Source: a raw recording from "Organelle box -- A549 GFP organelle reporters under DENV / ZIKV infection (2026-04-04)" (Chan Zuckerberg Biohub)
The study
Live A549 human lung adenocarcinoma cells, each well carrying one GFP-tagged organelle marker, are imaged in 3D every 6 hours on a spinning-disk confocal, either uninfected or infected with Dengue or Zika virus. The collection allows organelles to be compared across the three conditions over time.

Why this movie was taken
It is one of 18 fields (wells B2 and B5) of the GOLGA2 line under Dengue virus; this field is from well B2. Nobody chose it for what it shows. Left panel: GFP-tagged GOLGA2, a Golgi apparatus marker, as the archive's maximum projection, which may not span the full cell depth; gamma 0.7, fixed contrast, brightest parts can saturate. Right panel: label-free phase of the same field, one plane. 0.352 µm per pixel. Five frames, at 0, 6, 12, 18 and 24 h after the first frame; filming began a few hours after virus was added, exact delay and dose not given. No channel reports which cells are infected. Cells can move, divide or detach unseen between frames. No correction for bleaching, drift or focus.

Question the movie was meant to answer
Do the Golgi marker's distribution and brightness, and the cells' appearance and number, change over 24 h in a Dengue-exposed well, and if so, when and in which cells?

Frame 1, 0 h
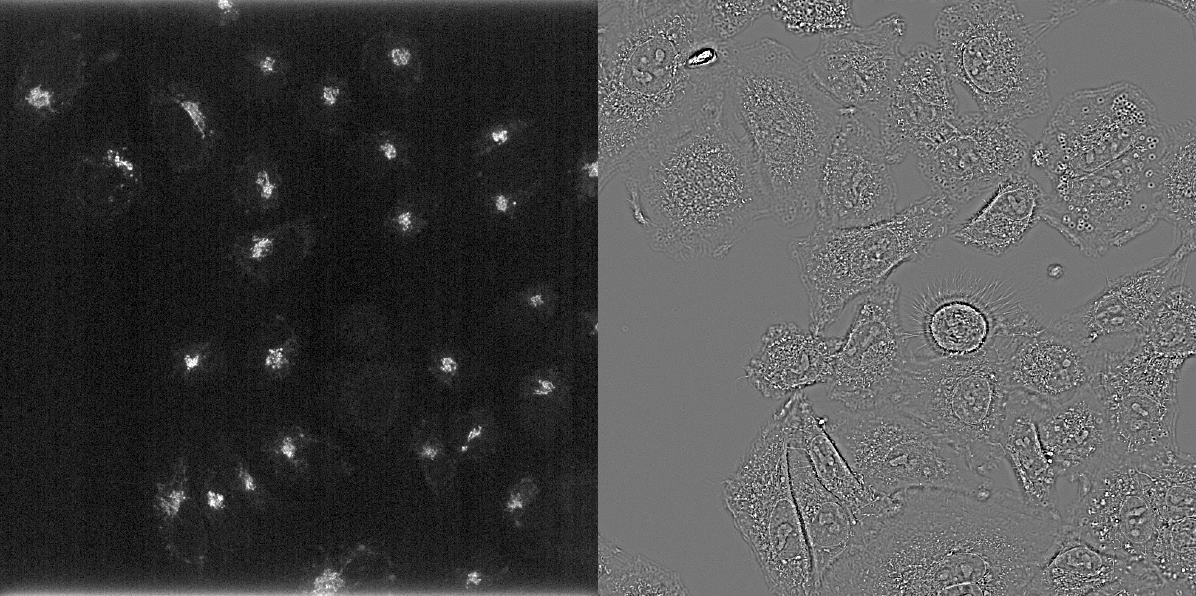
These A549 lung epithelial cells carry GFP on GOLGA2 (GM130), a matrix protein on the cis face of the Golgi that helps tether vesicles arriving from the ER and link stacks into a ribbon. In interphase, microtubules and dynein normally hold that ribbon near the centrosome, beside the nucleus. Dengue depends on this pathway: in other work, it replicates on remodelled ER, buds into the ER lumen, and matures through the Golgi, where furin cleaves prM in the trans-Golgi network. The experiment asks whether that traffic, or the cell's response to it, changes Golgi organisation or cell survival.

For now, most cells keep a compact juxtanuclear Golgi. The close-up resolves clustered puncta and short ribbons, looser in some cells and curved along the nucleus in one, a spread probably within normal variation. The cells are flat, spread and in contact, with open space beside them. One has rounded up on radiating retraction fibres and shows only faint diffuse GOLGA2, as expected if mitosis has dispersed its Golgi, although detachment or a limited projection depth could also explain this. A neighbouring pair contains many vacuole- or droplet-like bodies, yet retains compact Golgi. Infection had begun only hours earlier, if at all, in any given cell, so nothing here can be assigned to virus.

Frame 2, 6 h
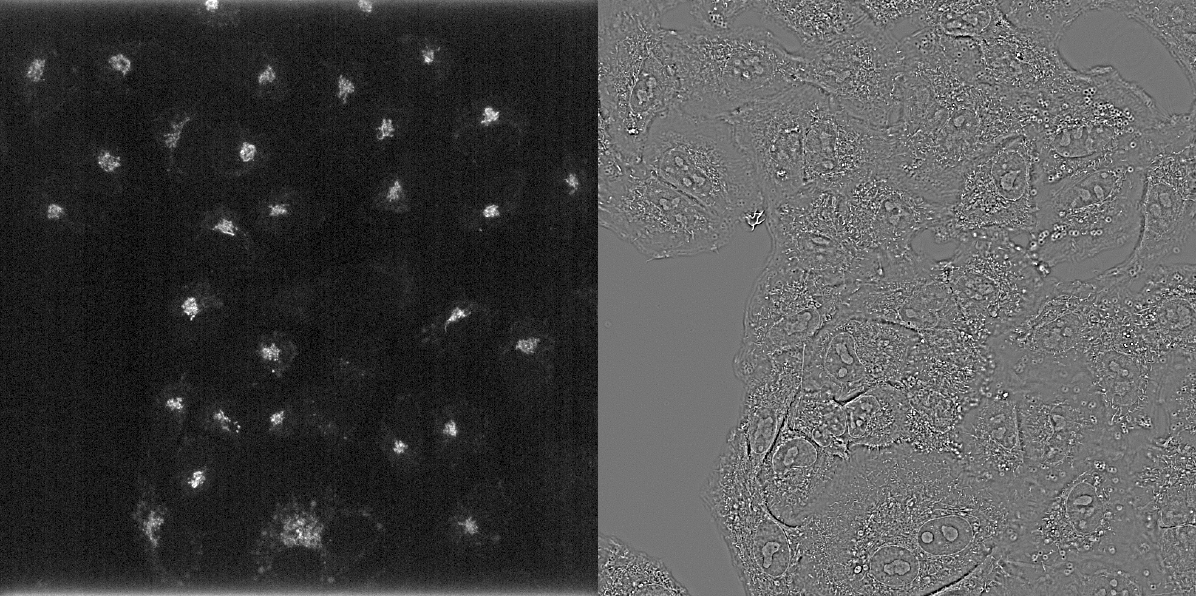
The Golgi holds its normal organisation through this interval: most cells still gather GOLGA2 into one compact juxtanuclear cluster, at similar brightness and in similar numbers. The cells have shifted and spread into a more continuous sheet, with no wave of rounding or loss. The broad, loose Golgi beside two nuclei belongs to a very large, probably binucleate cell that was cut off by the field edge at 0 h, so it is not fresh fragmentation. A few smaller cells show short strings or stray puncta, within the earlier variation.

The rounded cell has gone, and its area now holds flat cells with only faint GOLGA2, possibly its daughters, though six hours is too long to link them. A flat interphase neighbour was equally dim at 0 h, so low tag expression could also explain the rounded cell's faintness, weakening the mitotic-dispersal reading. Clearer nucleoli may reflect focus. Any infected cells have not visibly disturbed their Golgi.

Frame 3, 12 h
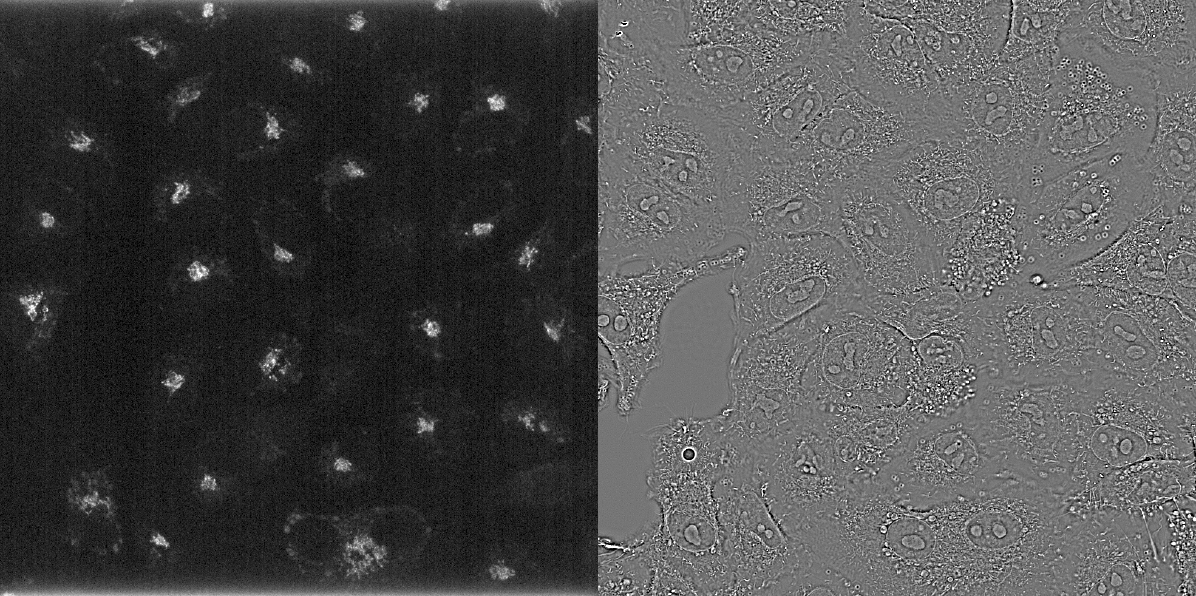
The Golgi still holds together across most of the population, while the cells spread into the remaining free space. They have closed the gap near the upper right and narrowed the larger one on the left, where a tapered cell extends toward the opposite margin. The adhesion and motility machinery is evidently working, and there is no wave of rounding or loss. GOLGA2 clusters stay similar in brightness and number.

One large, flat cell near the middle, with a broad nucleus and a smooth rounded outline, is the clearest exception: the cluster that was compact beside its nucleus at 6 h has opened into separate puncta. Its ribbon has probably loosened, which could reflect early infection, ribbon unlinking in G2 or ordinary remodelling; one cell at one time point cannot separate these. The binucleate cell keeps its broad Golgi, supporting a standing trait of that cell. Two cells crowded with droplet- or vacuole-like bodies show little GOLGA2, but those areas were dim at 6 h too, so no Golgi loss can be inferred. Similar droplet-filled cells occur in an uninfected well of this line, so they are not a sign of virus by themselves.

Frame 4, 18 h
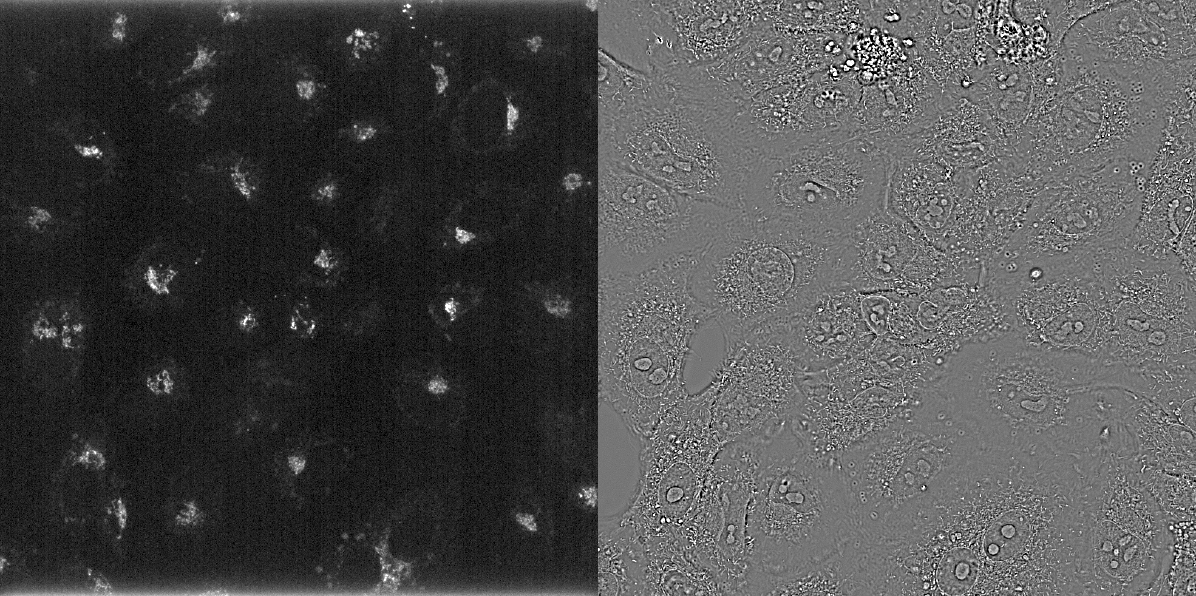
The Golgi now looks looser in more cells, though most still keep it gathered beside the nucleus. In several central and left-hand cells, GOLGA2 has opened from a tight cluster into crescents, separated puncta or an incomplete ring, while nearby cells stay compact at similar brightness. About two in five clusters are now irregular, against a quarter at 12 h, and their median radius has grown from 2.1 to 2.5 µm, so lateral links between stacks have probably weakened. In uninfected fields at this time only one in ten is irregular, although those cells are also dividing and filling their gaps, and two other Dengue fields loosen too. Cell cycle, migration or crowding alone therefore explain this poorly, and Dengue-altered ER-to-Golgi traffic becomes a stronger candidate, though no single cell is marked as infected.

The large cell that had a loosened Golgi is no longer recognisable. Two smaller neighbouring cells with small Golgi clusters lie near its former place, so it may have divided, which would favour the G2 reading for that cell, but six hours hides the link.

The sheet has nearly sealed the left gap, so spreading continues. Two dense, blebbed bodies not seen there at 12 h lie near the top and are probably dying or detaching cells; the larger shows little GOLGA2, while scattered bright puncta lie over or beside the smaller. There is still no widespread loss of cells.

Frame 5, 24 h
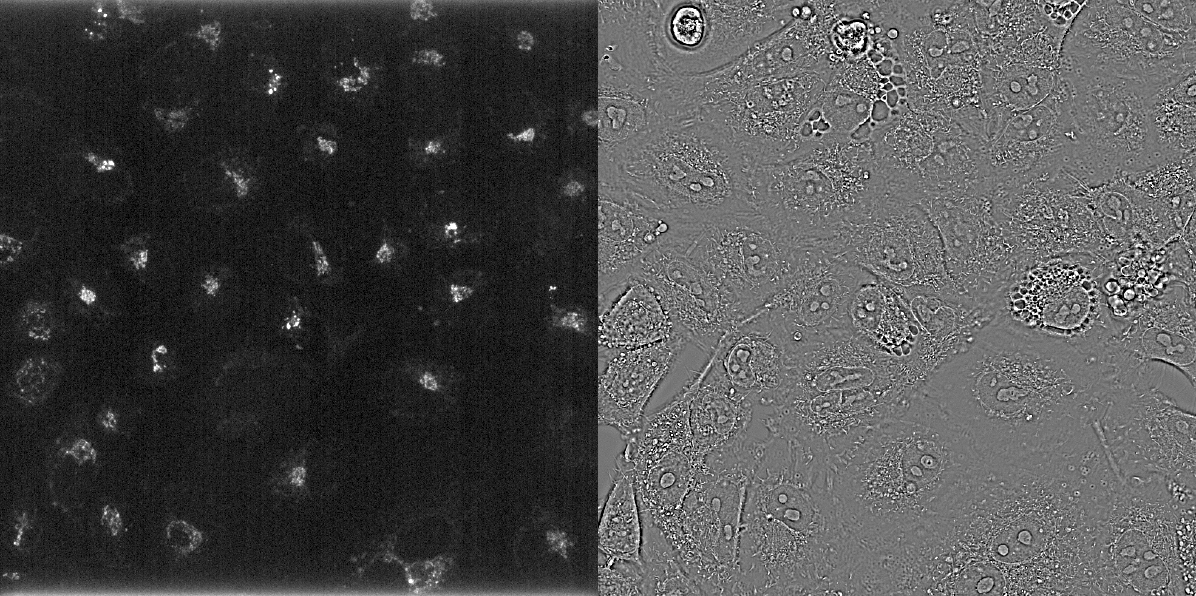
Cell stress now shows more clearly than any general Golgi breakdown. Large, closely packed vacuoles fill parts of at least four cells, ringing the nucleus in one on the right, and two rounded bodies and a blebbed cluster suggest dying or detaching cells. Swollen ER or endosomes could produce such vacuoles; a related virus, Zika, dilates the ER into paraptosis-like vacuoles in other cells (PMC7508361). Droplet-filled cells were present from the start and occur without virus, but these honeycomb vacuoles are absent from three uninfected fields and present in another field of this Dengue well, so infection stress is a reasonable candidate.

The Golgi responds unevenly. Near two vacuolated areas, GOLGA2 sits in coarse, bright globules, as if stacks had separated or swollen; the central one is probably the cell whose Golgi formed an incomplete ring at 18 h. Yet the ringed cell keeps a fairly compact Golgi, and similar globules occur in cells without obvious vacuoles. Two contracted cells at the left edge spread fine puncta around or over the nucleus, which could be stress or approaching mitosis.

Across the population the looseness persists rather than resolving: nearly half the clusters are irregular and the median radius stays near 2.4 µm, against about one in seven and 1.9 µm in uninfected fields. The ribbon is thus loosened in many cells but not dispersed. The left gap has not sealed; cells beside it have drawn in. There is no mass loss, and which cells are infected remains unknown.

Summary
GOLGA2 marks the cis-Golgi, which A549 cells usually hold beside the nucleus using microtubules, dynein and links between stacks. In other work, Dengue virus buds into the ER and matures through this pathway. At 0 h most cells had compact juxtanuclear Golgi, and one rounded cell showed only faint, diffuse signal. By 6 and 12 h the cells had spread into a more continuous sheet with Golgi still compact, except for loosening in one large flat cell at 12 h. At 18 h many cells carried open crescents or separated puncta, and the first dense, blebbed bodies appeared. At 24 h the loosening persisted: some Golgi were compact, others lacy, and some had become coarse globules. Closely packed vacuoles filled parts of at least four cells, beside a few rounded or blebbed bodies. Cells at the left margin drew in, leaving the gap unsealed. The population kept its Golgi beside the nucleus but with a looser ribbon in a large minority, while a few cells developed late stress.

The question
Largely yes for distribution. Irregular Golgi clusters rise from about 12% at 0 h to 25% at 12 h, 41% at 18 h and 45% at 24 h, and median radius from 2.0 to 2.4 µm. Three uninfected fields stay at 10 to 20% and about 2 µm, even as their cells multiply and crowd, while two other Dengue fields, one from a second well, reach nearly half by 24 h. The change therefore goes with Dengue exposure from about 18 h, though only two wells per condition were compared. Very bright globules alone did not separate the conditions. In other work, GM130 spreads and expands in Dengue-infected BHK-21 and Vero cells by 48 h (PMC8648732). Brightness shows no Dengue-specific change: signal per cluster falls by about a quarter, within the range in uninfected fields, so bleaching or another shared effect is enough. Golgi clusters rise from 30 to 39, so there is no mass loss; uninfected fields rose more, but began sparser, and other Dengue fields roughly doubled. Appearance changes most at 24 h, in the vacuolated, rounded and contracted cells; refractile area nearly quadruples from 12 to 24 h, with no comparable rise in uninfected fields. Which cells are infected, and whether virus acts on the Golgi directly, needs an infection marker.

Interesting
1. Packed vacuoles at 24 h differ from the discrete droplet-like bodies seen at 0 h, which also occur in uninfected wells. They were absent from the three uninfected fields but recur in another field of this Dengue well. One ringed cell keeps a fairly compact Golgi, while a central vacuolated cell has globules, probably after an incomplete ring at 18 h. Swelling of ER or endosomes may not require Golgi collapse. The vacuoles are clear; their identity and cause are uncertain. Test: image ER, endosome and lipid-droplet markers with Dengue antigen, alongside uninfected cells.

2. A very large, probably binucleate cell holds a broad GOLGA2 network beside its two nuclei from 6 to 24 h. Golgi size and layout may scale with ploidy or centrosome number. I am fairly sure it is the same cell, less sure of the explanation. Test: stain DNA and centrosomes, and measure Golgi volume in mono- and binucleate cells.

3. Some flat interphase cells near the centre show little GOLGA2 throughout, beside bright neighbours. Uninfected wells contain such dim cells too, so uneven tag expression is likely, though limited projection depth could contribute; this could mimic Golgi loss. Test: stain endogenous GOLGA2 and a second Golgi protein, with full-depth stacks.

